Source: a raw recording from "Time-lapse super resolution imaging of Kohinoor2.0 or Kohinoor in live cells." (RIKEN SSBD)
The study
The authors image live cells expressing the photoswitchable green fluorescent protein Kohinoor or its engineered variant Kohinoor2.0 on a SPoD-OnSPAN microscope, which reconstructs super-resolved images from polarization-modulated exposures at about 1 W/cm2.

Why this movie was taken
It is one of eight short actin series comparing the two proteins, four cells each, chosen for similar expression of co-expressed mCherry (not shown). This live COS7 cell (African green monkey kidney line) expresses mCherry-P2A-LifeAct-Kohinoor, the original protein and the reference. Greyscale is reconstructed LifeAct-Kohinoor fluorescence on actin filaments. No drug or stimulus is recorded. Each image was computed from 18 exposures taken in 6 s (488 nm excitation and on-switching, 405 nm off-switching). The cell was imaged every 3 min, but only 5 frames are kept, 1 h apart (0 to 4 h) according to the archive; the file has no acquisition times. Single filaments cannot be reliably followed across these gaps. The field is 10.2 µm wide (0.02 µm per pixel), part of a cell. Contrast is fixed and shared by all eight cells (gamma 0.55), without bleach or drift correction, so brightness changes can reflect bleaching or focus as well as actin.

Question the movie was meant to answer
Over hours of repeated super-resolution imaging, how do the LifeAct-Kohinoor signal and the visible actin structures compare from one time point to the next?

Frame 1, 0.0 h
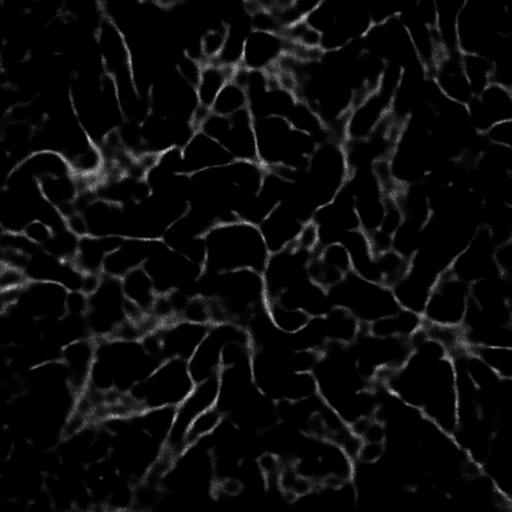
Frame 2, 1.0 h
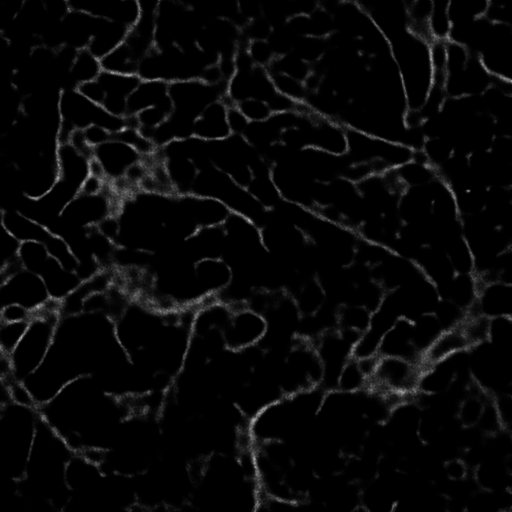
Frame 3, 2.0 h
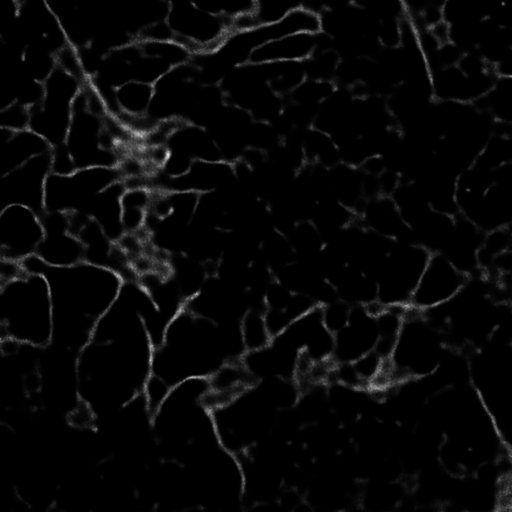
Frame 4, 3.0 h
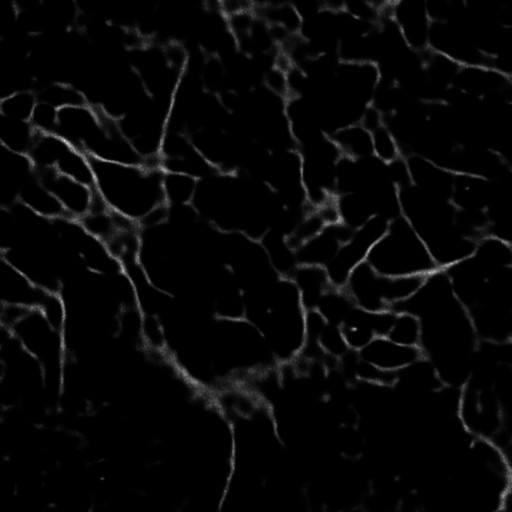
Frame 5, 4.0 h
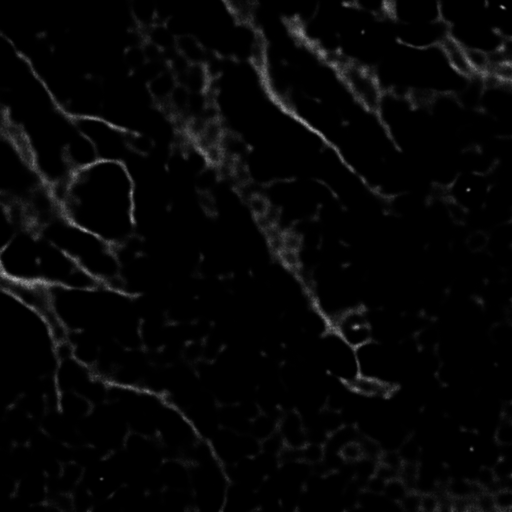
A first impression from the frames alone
A randomly oriented actin mesh acquires a shared direction at 3 h and becomes parallel tracts by 4 h. From 0 to 2 h the LifeAct-labelled strands point in many directions and join at nodes. At 3 h more of them share one oblique direction. At 4 h several tracts a few micrometres long run roughly parallel along it. The same direction appears at two successive hours, so this is unlikely to be one chance focal slice. Myosin II and crosslinkers can align mesh under directional tension. Other candidates are cell polarisation or migration, light stress accumulated over about 60 to 80 rounds, or a slow change of focus toward a layer with different organisation. No stimulus is recorded, so the cause is open.

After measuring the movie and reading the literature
One cell's actin strands share a direction later
In one small patch of one cell out of six measured, actin strands with no overall common direction at 0 to 2 hours lay mostly along one diagonal at 4 hours and more weakly at 3 hours, but the hourly images cannot show whether the same network realigned.

What this needs and lacks comes first. To claim that one network realigned, structures must be followed through the 3-min images, with z-stacks and the cell outline. None is available, and hourly images are almost unrelated (correlation 0.14 from 3 to 4 h). A count also speaks against generality: of six cells measured, only this one goes from no overall order to two successive ordered frames; 0 of 5 sisters do.

What is seen is narrower. Whole-field order of the actin strands is 0.13, 0.06, 0.04, 0.26 and 0.39 at 0 to 4 h, with an axis near 47 degrees in the last two. Frame 5 is the most ordered of 31 frames. With 128-pixel independent patches it survives correction for 31 frames (0.013), with 171-pixel patches it does not (0.37); frame 4 survives in neither. Frame 4 has an unordered quadrant, and at 1 h one quadrant was already ordered near the late axis.

The images are single reconstructions, not projections. Each is computed from 18 exposures, and 5 are excerpted from a 3-min series. Reconstruction is unlikely to have produced the order: pooled axial bias over six cells is 0.05. Dimming and blur did not produce it either. Excerpting could: with five hourly samples of a network whose order comes and goes, a late ordered pair can arise by sampling. A changed plane or region could too. Fine-scale power is lowest in frame 5, although the authors used a Z-drift compensator and state that position and depth were kept.

The counts do not fit simple loss of off-axis strands. On-axis strand rose 89% from 2 to 3 h while off-axis fell 17%; then off-axis fell 49% and on-axis 23%. This is compatible with realignment and equally with sampling different structures. The repeated axis is weak evidence, since 8 of 21 successive sister pairs also agree within 15 degrees.

The cause is untested. Ordinary turnover in a cell with a preferred axis is the best-supported explanation (60%), real tension-driven bundling 20%, plane or region change 15%. The nearest opened paper, PMC7877910, already shows cortical mesh becoming bundles through myosin II pulses in U2OS and MEF cells; PMC6432717 shows confined fibroblasts progressing to parallel fibres over hours. The source paper, PMC8350982, has no orientation analysis in the passages read. What is left as new is an hourly order measurement in one field of one COS7 cell.

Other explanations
1. True remodelling of mesh into aligned bundles under tension: about 20%. For: on-axis strand rises 89% from 2 to 3 h; broad bands and thin strands share the axis. Against: no continuity, 1 of 6 cells, no myosin or adhesion data. Untested.
2. Change of focal plane, or movement of the cell past the window, as main cause: about 15%. For: nearly uncorrelated images; least fine-scale power in frame 5 (0.0037 against 0.0065-0.011 in frames 1-3); dim honeycomb texture. Against: Z-drift compensator, and the Fig. 5 caption states same position and focal depth per column; strands still sharp. Plain blur does not create order in frames 1-3 (S 0.01-0.08), but another plane could hold other structures.
3. Polarisation or reconstruction bias: about 2%. Pooled axial bias 0.05 over 31 frames.
4. Bleaching or display clipping alone: about 1%. Dimming shams stay at 0.03-0.16, and sisters that dim more do not reach this order.
5. Light stress or LifeAct effect: about 2%. The paper reports no indication of phototoxicity in its 4 h Kohinoor2.0 observation; no unilluminated control here.

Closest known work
PMC7877910 (opened in passages), nearest: cortical actin meshwork in U2OS and MEF cells reorganised into bundles by myosin II pulses. Same: mesh to bundles in unstimulated interphase cells. Differs: continuity shown at 10-30 s intervals, myosin and adhesions imaged, blebbistatin almost abolished bundle formation, no field-wide axis measured in the passages read. It also describes dorsal stress fibres perpendicular to fusing arcs being disassembled by ADF/cofilin.
PMC6432717 (opened in passages): fibroblasts on circular islands go from circular to radial to chiral to parallel fibres over hours. Differs: freshly seeded, confined, whole-cell.
PMC12685303 (not opened, abstract): theory of nematic bundles forming from a uniform isotropic actin gel.
PMC9061773 (not opened, abstract): orientational order parameter followed in live cells during EMT; other trigger and scale.
PMC8350982 (opened in passages): same images, no orientation analysis found.
What is left as new: only an hourly order measurement in one COS7 field, without a tested cause.

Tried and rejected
My earlier reading, that order came mainly from loss of off-axis strand with aligned strand unchanged, is withdrawn: it held only for 0 h against 4 h without brightness matching. My estimate that a repeated axis has a one-in-nine chance is also dropped, because sister cells keep an axis more often than chance. Rejected as sole causes: few long strands, threshold, dimming or clipping, fixed instrument axis, blur. Registration found no convincing shift, so a stage jump is neither shown nor excluded. A check failed on a library argument; a check's angle convention was mirrored and corrected. Searches: checks.

